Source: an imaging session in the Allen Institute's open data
# A motor cortex neuron that fetches the spout and lets go when the tongue arrives

On this day a mouse earned water with one neuron in its motor cortex. Whenever the cell was active, a motor drew a drinking spout towards the mouth. The mouse succeeded 98 times in a row, and the experimenter left a suspicious note in the record, asking whether the chosen cell was simply a lick neuron.

It was not, at least in the simple sense. The neuron burst while the spout was on its way and lost half its signal within about half a second of the tongue touching it, just as a different set of cells fired. It belonged to a scattered group of neurons that were also active together with no task at all. When the spout was made four to five times harder to move, the neuron's bursts grew barely taller. The mouse appears to have solved the task by calling up a state that its cortex already had, more often and at the right moment.

## The circuit and the task

The upper layers of motor cortex combine sensory input with signals about the animal's state and intended movements, and pass the result to the deeper output layers. A brain-computer interface gives one of these cells, the conditioned neuron, a direct effect on the world. In other mice on this task, that neuron is picked from among the most active cells. It typically increases its activity over tens of trials, more than most of its neighbours do, and local connections change as well (Daie and colleagues, bioRxiv preprint, 2026).

Here, 272 neurons, out of many more labelled ones, were followed 30 times a second in a patch of primary motor cortex about 0.55 mm wide and 110 µm deep, near the top of layer 2/3. The mouse was a head-fixed adult male of a line carrying the calcium indicator XCaMP-G and the light-gated channel ChRmine. The records do not say which cell types were labelled, or how much training the mouse had already had. They mention stimulating 30 inhibitory cells with light before and after training, so the population probably includes some inhibitory neurons.

Each trial began with the spout being pulled away, followed about 0.2 s later by a tone. The conditioned neuron then had ten seconds to bring the spout back to a goal position, where the next lick released water. After drinking, the neuron had to fall quiet for 0.3 s, and the next trial came about 2 s later. After an 11-trial warm-up, the mouse completed 120 trials in 19 minutes. Unless stated otherwise, the numbers describe its unbroken run of successes, leaving out the first trial. A separate recording of almost four minutes shows the same cells with no task.

Activity is given as ΔF/F, the rise in fluorescence as a multiple of the resting level, or in standard deviations (SD) of a cell's own signal. Timing relative to behaviour is good to about 0.05 s.

## The burst ends when the tongue meets the spout

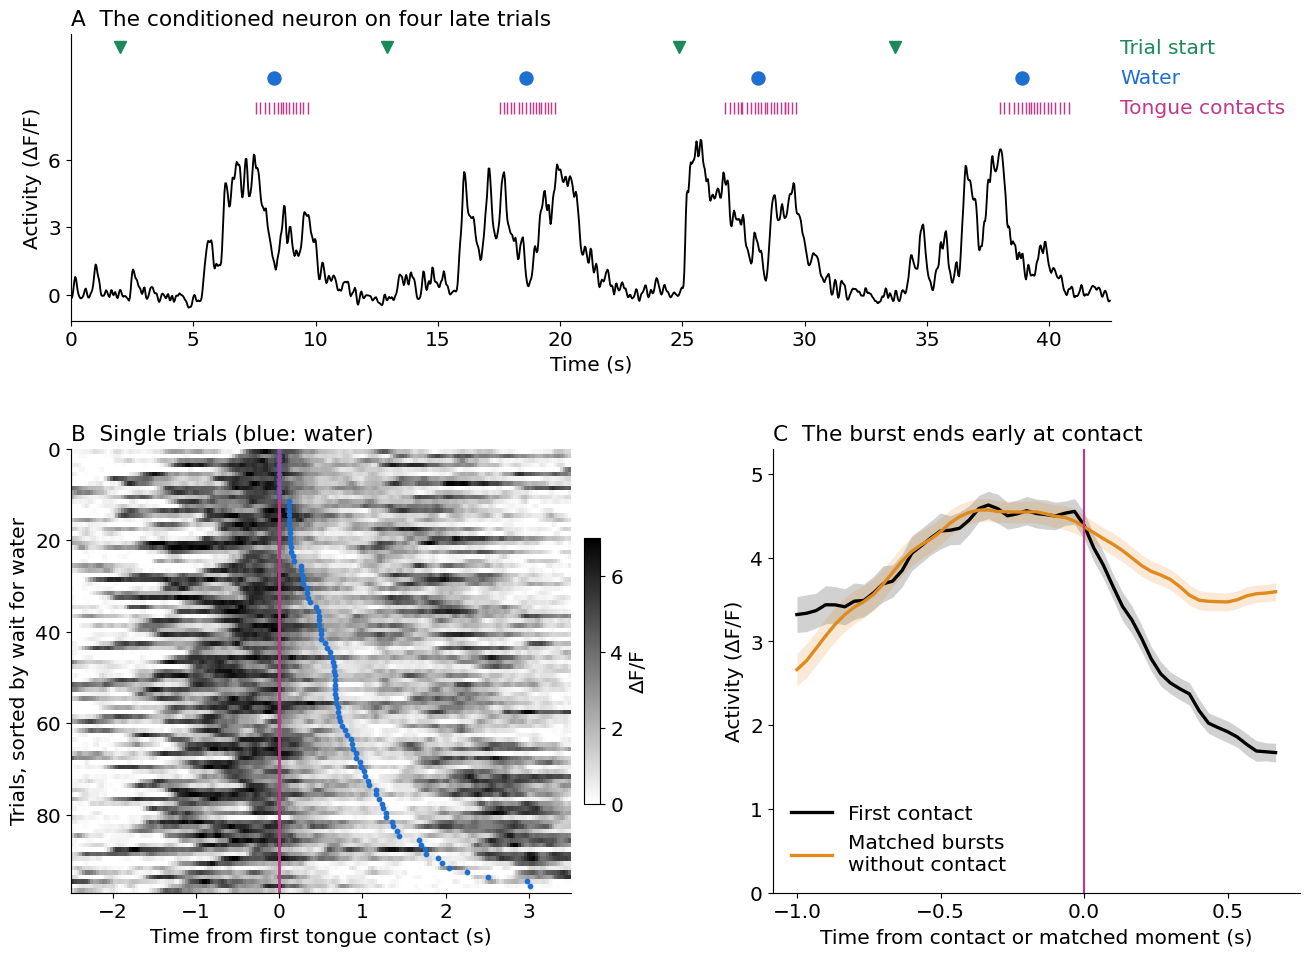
The conditioned neuron produced more calcium events than any other cell in the field, 21 a minute against a median of 2.2. It was bound to be active before licking, because its activity brought the spout within reach. Nothing in the task required what came next. Its signal fell from 4.5 ΔF/F just before the first tongue contact to 2.1 about half a second later, and it fell on 93 of 97 trials.

Any burst ends eventually, but these ended early. Bursts with the same recent history during the approach, with no contact, fell only to 3.5 (panel C). Matched bursts drawn from any part of the trial cycle fell to 2.9. Water was not the trigger either. The tongue usually reached the spout before the spout reached its goal, and first contact preceded water by a median of 0.66 s. On 41 trials where water was still more than 0.7 s away, the signal halved just the same, from 4.1 to 2.0. The neuron thus eased off while the job was unfinished, leaving the mouse licking a dry spout.

The neuron's activity was only weakly related to the lick rate at the same moment (correlation 0.12) and more strongly to the lick rate 1.3 s later (0.42). For 43% of the time it spent strongly active, above 2 ΔF/F, there was no contact within half a second.

Licking did not simply inhibit the cell, however. It often burst again as drinking wound down, averaging 2.6 ΔF/F around the last lick. Stray licks or short bouts between trials, 11 in all, went both ways. Nine began with the cell fairly quiet, and its signal rose from 0.8 to 3.9. Two began during a burst, and it fell from 3.8 to 1.5. The cell is therefore tied to licking in some way, and the drop may not depend on the spout's arrival.

One explanation is that the neuron takes part in an act of reaching or straining for the spout, which stops when the target is found. Which act remains a guess, because the sensor registered only contacts and no video was available. Licking at the air cannot be excluded. One clue argues against it: licking displaced the brain sideways by about 2 µm, whereas contact-free bursts came with only 0.3 µm, close to the resting 0.2 µm.

## The neuron is a late member of a scattered group

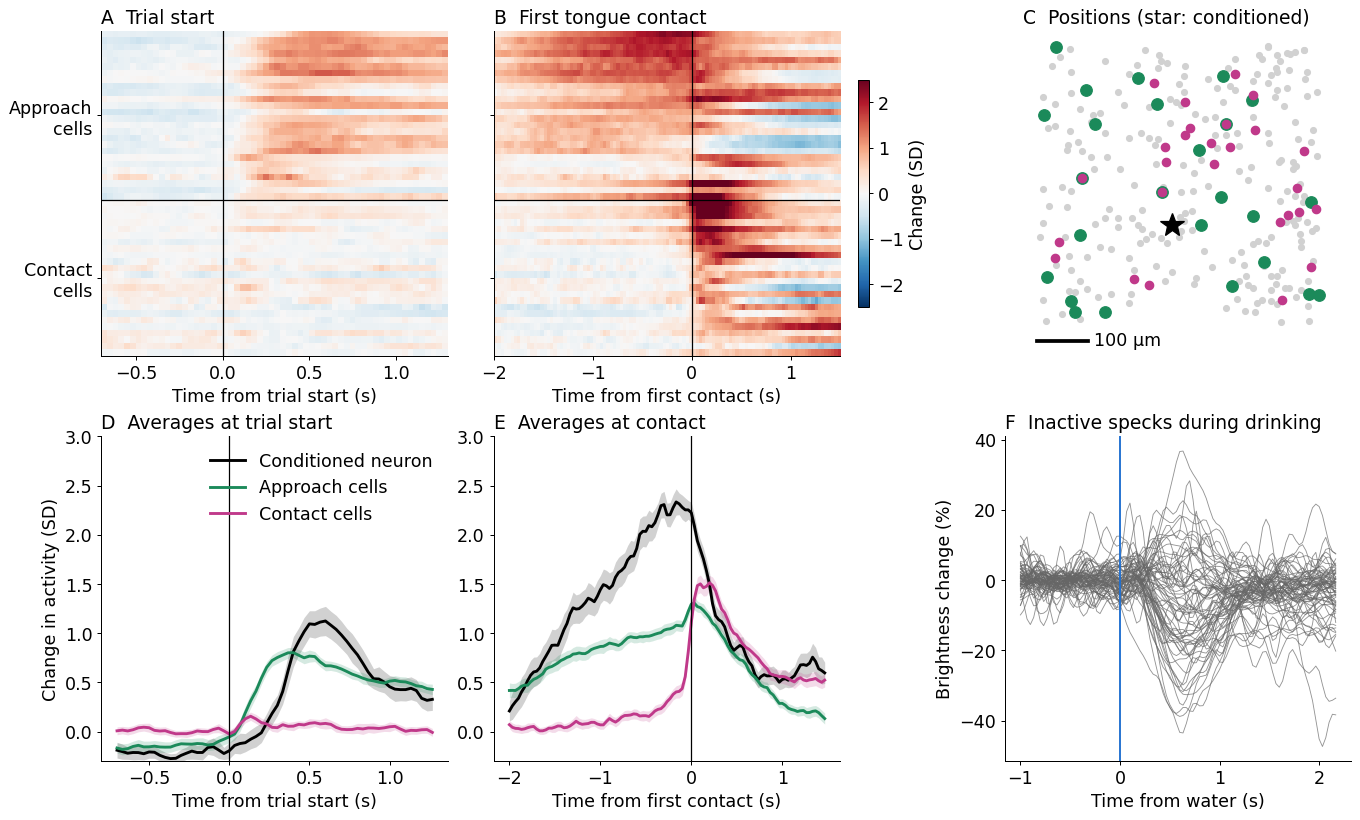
Twenty-five other neurons, 9% of those followed, rose by more than half an SD at trial start, beyond what time-shifted activity produced by chance. All 25 were also active as the spout drew near, so I call them approach cells (panels A and B, which show the slower trials, with the conditioned neuron in the top row). Across the whole field, the response at trial start predicted activity just before contact on separate, slow trials (correlation 0.75). Much the same cells answered the start signal and accompanied the later effort.

The approach cells reached half their response about 0.15 s after the spout began to withdraw. They were rising before the tone, so the withdrawal itself is the likelier trigger. The conditioned neuron took 0.33 s, longer than any of the 25, whose times ranged from 0.06 to 0.23 s (panel D). By the time of contact it had overtaken them, as expected of the cell that had to fetch the spout. Its delay would suit a cell that needs sustained input to get going, although a nonlinear indicator could exaggerate this impression.

The group was not a local clump. Its members lay a median of 245 µm from the conditioned neuron, against 238 µm for all cells, and the closest was 56 µm away (panel C). Stray light from neighbours therefore cannot explain their shared activity. In held-out stretches of the task, cells more than 50 µm away predicted the conditioned neuron's trace with a correlation of 0.77, or 0.75 after allowing for brain movement. The tissue immediately around the cell managed only 0.23.

A shared input, perhaps from the thalamus or another cortical area, would produce such a dispersed group, and during trials some members may also be sensing the moving spout. Approach cells tended to fluctuate continuously, whereas typical cells in the field gave isolated events. Some may be inhibitory: in mouse premotor cortex, fast-spiking interneurons fire earlier and longer than pyramidal cells around licking (Giordano and colleagues, Journal of Neuroscience, 2023). Their identity here is unknown.

## The first lick comes with a brief volley in other cells

Most of this circuit was quiet most of the time. Nearly a third of the cells, 31%, gave less than one detectable event a minute, and a typical event lasted 0.4 s at half its height. In a 0.6 s window between trials, a median of 2 cells had an event. Late in the approach, 9 did. Around the first tongue contact, 25 did.

On average, 111 cells brightened at contact and 16 dimmed. Because the brain moves when the tongue does, both 25 and 111 are upper estimates. Thirty-six still brightened after everything that tracked movement was discounted, a harsh test for cells that really follow licking. The 27 strongest of these are the contact cells in the figure. They brightened by a median of 44%. Inactive specks in the same tissue, fluorescent structures with no clear calcium events that include some silent cell bodies, changed by 3%.

Three contact cells were also approach cells, about as many as chance would give, and a cell's activity during the approach said almost nothing about its jump at contact (correlation 0.11). The volley was dependable as a whole, appearing on 91 of 97 trials, but its membership varied. The median contact cell gave a distinct event on 23% of first contacts, and the most reliable on 84%.

The volley favoured the beginning of licking. On trials with a long wait for water, the group jumped by 0.68 SD at the first, dry contact and by only 0.24 SD at the later lick that released water. It was already rising as the tongue landed, so these cells may help launch the licking bout, but the timing is too close to rule out a response to touch. Whether they help end the conditioned neuron's burst is open. Larger volleys did not reliably bring larger drops, and a volley of about half the size accompanied the stray licks, when the neuron usually rose.

## Much of the apparent reward response is probably tissue movement

About 0.6 s after water arrived, 192 of the 272 cells brightened or dimmed reliably. This looks like a reward signal reaching 71% of the circuit. But 48 of 68 inactive specks, also 71%, did the same (panel F of the figure above). They changed by a median of 11%, some up and some down, and largely recovered within another second. Over the same interval the image matched its usual appearance less well.

Drinking most probably pushed the cortex through the plane of focus, a known hazard of imaging in behaving mice (Ryan and colleagues, Journal of Physiology, 2020). Real reward responses may lie underneath, but they cannot be counted here. The shift is unlikely to explain the conditioned neuron's drop at contact. That drop was far larger, and it occurred before water, when the focus change was less than a third of its size during drinking.

## A harder task brought longer trials and barely taller bursts

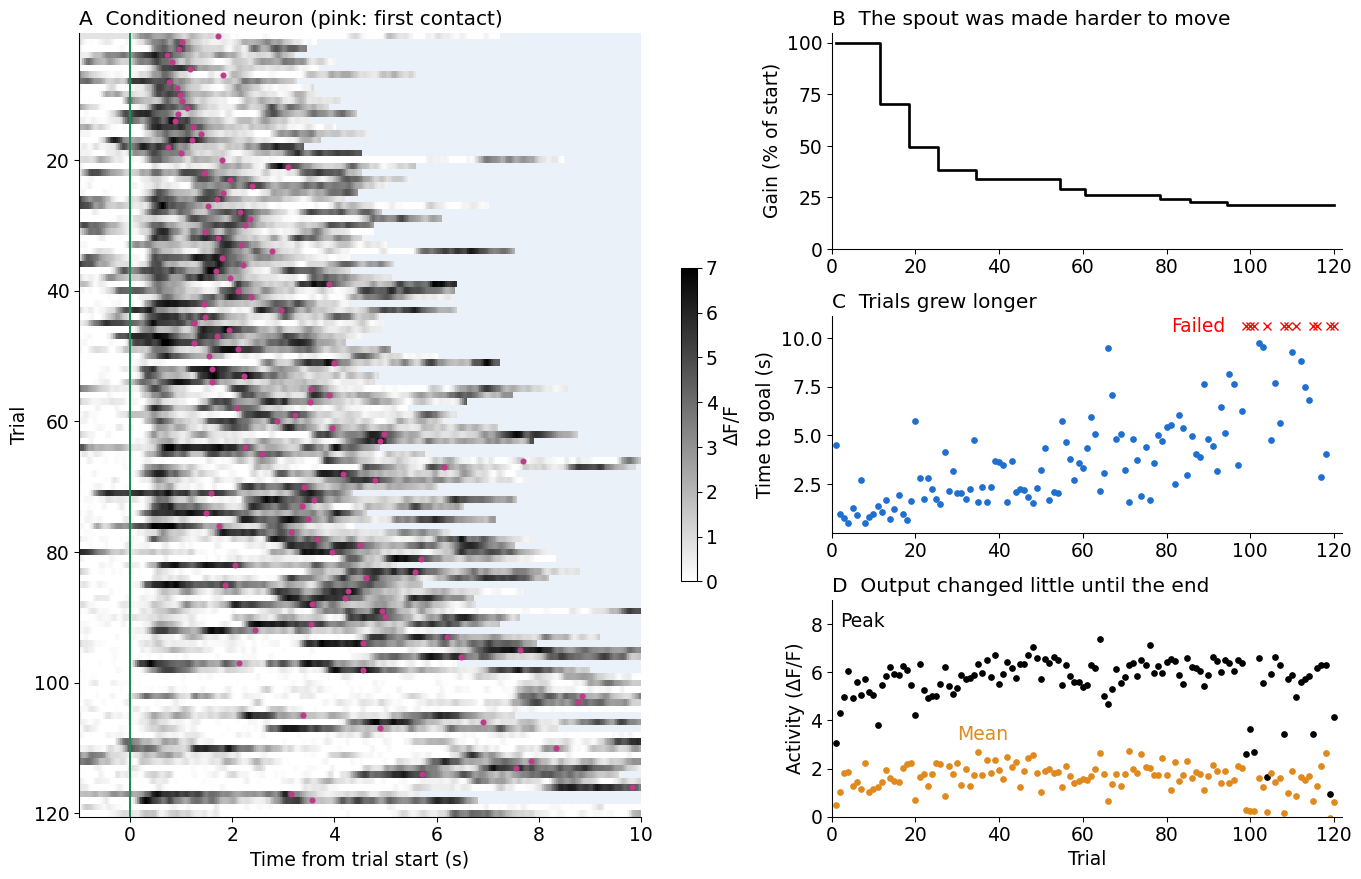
The conditioned neuron had little to learn at the outset. It succeeded on all 11 warm-up trials and then brought the spout to its goal in a median of 0.95 s over the first 11 trials of the main run. The gain, meaning the spout speed earned by a given amount of activity, was then lowered nine times, ending at 21% of its starting value.

The neuron made up little of the difference. Between trials 2–25 and trials 79–98, its highest signals rose by 12%, from 5.7 to 6.4 ΔF/F, much as the median cell's did, and all of that rise had occurred by mid-session. Its overall mean went from 1.6 to 1.7. The median time to goal grew from 1.3 to 5.0 s. Strong activity lasted longer in each approach, 2.25 s against 0.9 s, as the lower gain demanded. But the time spent below that level grew far more, from 0.45 to 3.3 s.

The shape of a trial changed accordingly (panel A). At first, one burst triggered by the trial start did all the work. Later that burst was followed by a pause and then a second, loosely timed effort. The conditioned neuron's opening response shrank by a little over 40%, while that of the approach cells held up (0.63 SD early, 0.83 SD late).

Activity in the last second before contact did grow, from 3.4 to 4.7 ΔF/F, partly because longer bursts filled that second. The conditioned neuron gained about 0.7 SD, approach cells 0.32 SD on average and the median remaining cell nothing. The neuron ranked 18th of 272, ahead of more than nine cells in ten, or two in three if growth is measured just before water. This fits the picture in other mice, where few cells change and the conditioned neuron typically outgrows 86% of its neighbours (Daie and colleagues).

The neuron may have been close to a ceiling, in its firing or in what the indicator can report. A mouse that never failed also had only modest reason to find a better strategy. An early approach supplied only about a third of the activity that a late one needed, and the ten-second limit let the mouse make up the rest by taking longer.

## The group's state foretells fast trials, and it flags in failures

The approach cells carried information before a trial began. The more active they were in the preceding second, the sooner the tongue reached the spout (rank correlation −0.44, after removing the session's slow trend). Contact came about 30% sooner on the most active third of trials than on the least active third. The relation survived allowing for the conditioned neuron's own activity (−0.34). The average of all cells predicted nearly as well (−0.36), so this may be general alertness or an early start to moving, and need not be a specific plan.

After trial 98, performance broke down abruptly, and 11 of the last 22 trials failed. A small downward shift in the recorded signal from trial 108 could account for at most one of them. On the failures the conditioned neuron was strongly active for only 8% of the time, against 45% during the preceding successful approaches. Its partners flagged too, although they had no control over the spout. Their response to trial start fell to a third of its recent size, from 0.83 to 0.28 SD. It was similarly small on the six failures that followed a success, when the spout withdrew the full distance.

The neuron had not worn out. On the successful trials scattered among the failures it still peaked at 6.4 ΔF/F, against 6.5 just before. But even these trials were slow, taking a median of 7.5 s, and the group's opening response was only about 0.6 SD. The whole group seems to have been called upon less often. Satiety after more than 100 rewards is a plausible cause, and so is discouragement, since the last cut in gain came four trials before the first failure. The session cannot separate them.

## The same group is active with no task

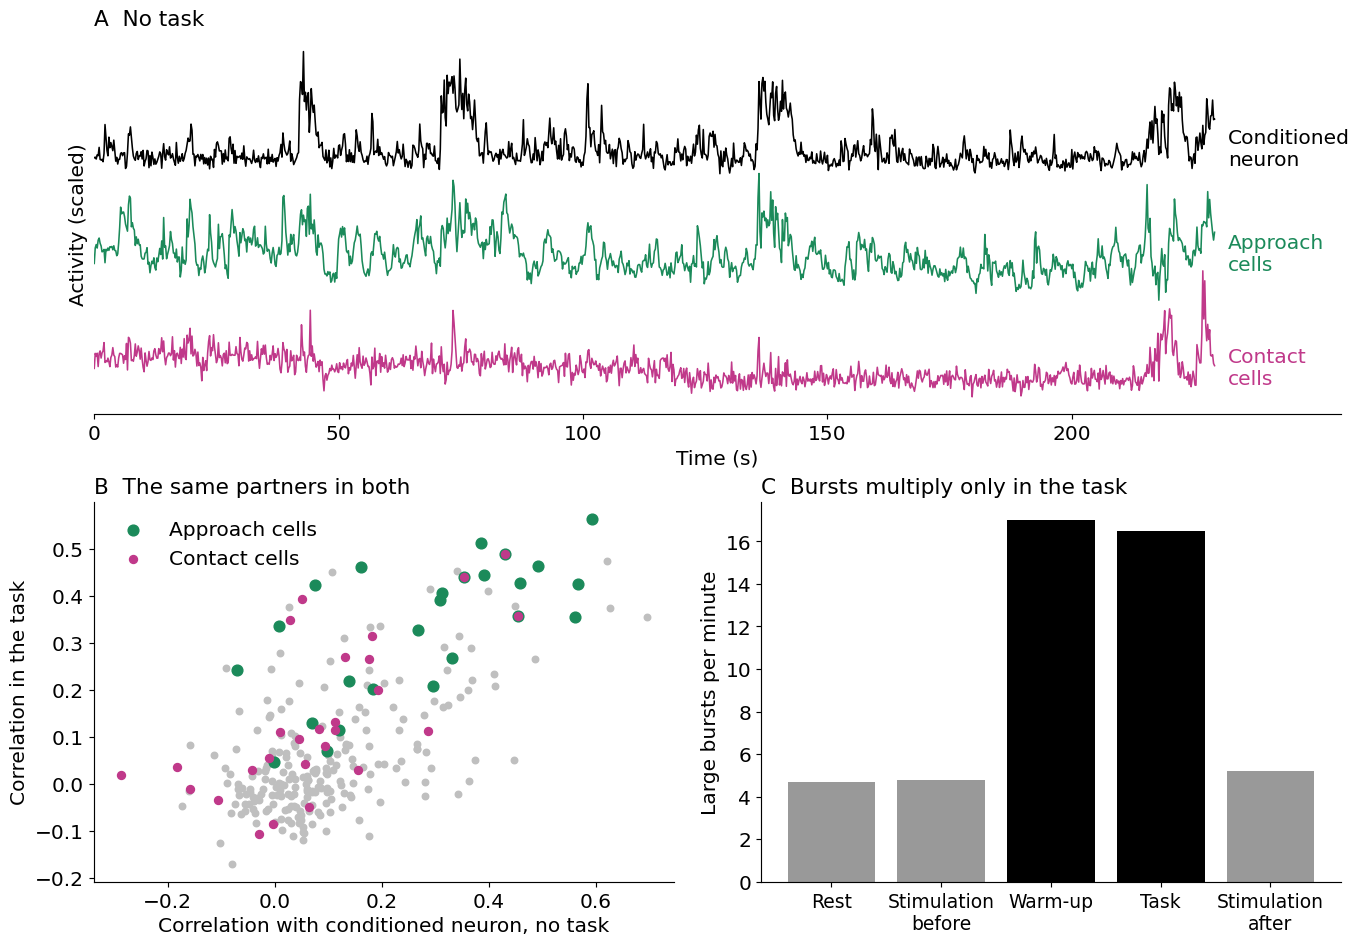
With no trials running, the conditioned neuron still produced large bursts, including plateaus of up to 7 s. Relative to its resting brightness, these were at least as tall as its bursts in the task. The approach cells, identified purely from the task, rose with it (correlation 0.57, against 0.63 in the task). Much of this came from four long bursts, during which the mouse may have been moving, and random groups of the same size typically reached 0.39. Contact cells did no better than that. Cell by cell, however, approach cells stood out, with a median correlation of 0.28 against 0.07 for the others.

Across the field, the neuron's closest partners at rest tended to be its closest partners at work (correlation 0.62, panel B). A weighting of distant cells derived only from the rest recording predicted its task activity with a correlation of 0.54, better than the 0.40 from a plain average of those cells. Rest did not contain the whole task pattern, since weights from the task itself reached 0.77.

What the task changed most was how the bursts were dealt out in time. Bursts exceeding half the cell's peak height came about 5 times a minute at rest and about 17 times a minute in the task, a rate already reached in the warm-up (panel C). The long plateaus disappeared, and none of these bursts lasted more than 2.3 s during the run of successes.

Little of this outlasted the task. In the two 18-minute periods of light stimulation that bracketed training, the neuron burst 4.8 times a minute before and 5.2 times after. Its pattern of correlations with 39 other cells monitored throughout was nearly identical in the two periods (0.97). Such measures would miss subtle synaptic changes, but they show no lasting reorganisation around this cell.

## What this suggests

Monkeys can learn to control an interface within minutes when it asks for activity patterns their cortex already produces (work summarised and modelled by Feulner and Clopath, PLoS Computational Biology, 2021). This session looks like a one-neuron version of that situation. The spout was wired to a vigorous member of an existing group, one that the start of a trial readily ignited. Training on earlier days may have helped to shape that group.

My interpretation is that the mouse controlled that group, probably through some movement or effort, and that the conditioned neuron came along with it. This would explain the immediate success, the small response to a harder task and the shared lapse at the end. It rests on correlations in one mouse on one day. Video of the face and paws would show whether the group has a bodily counterpart, and stimulating contact cells during the approach would test whether they can end the burst.

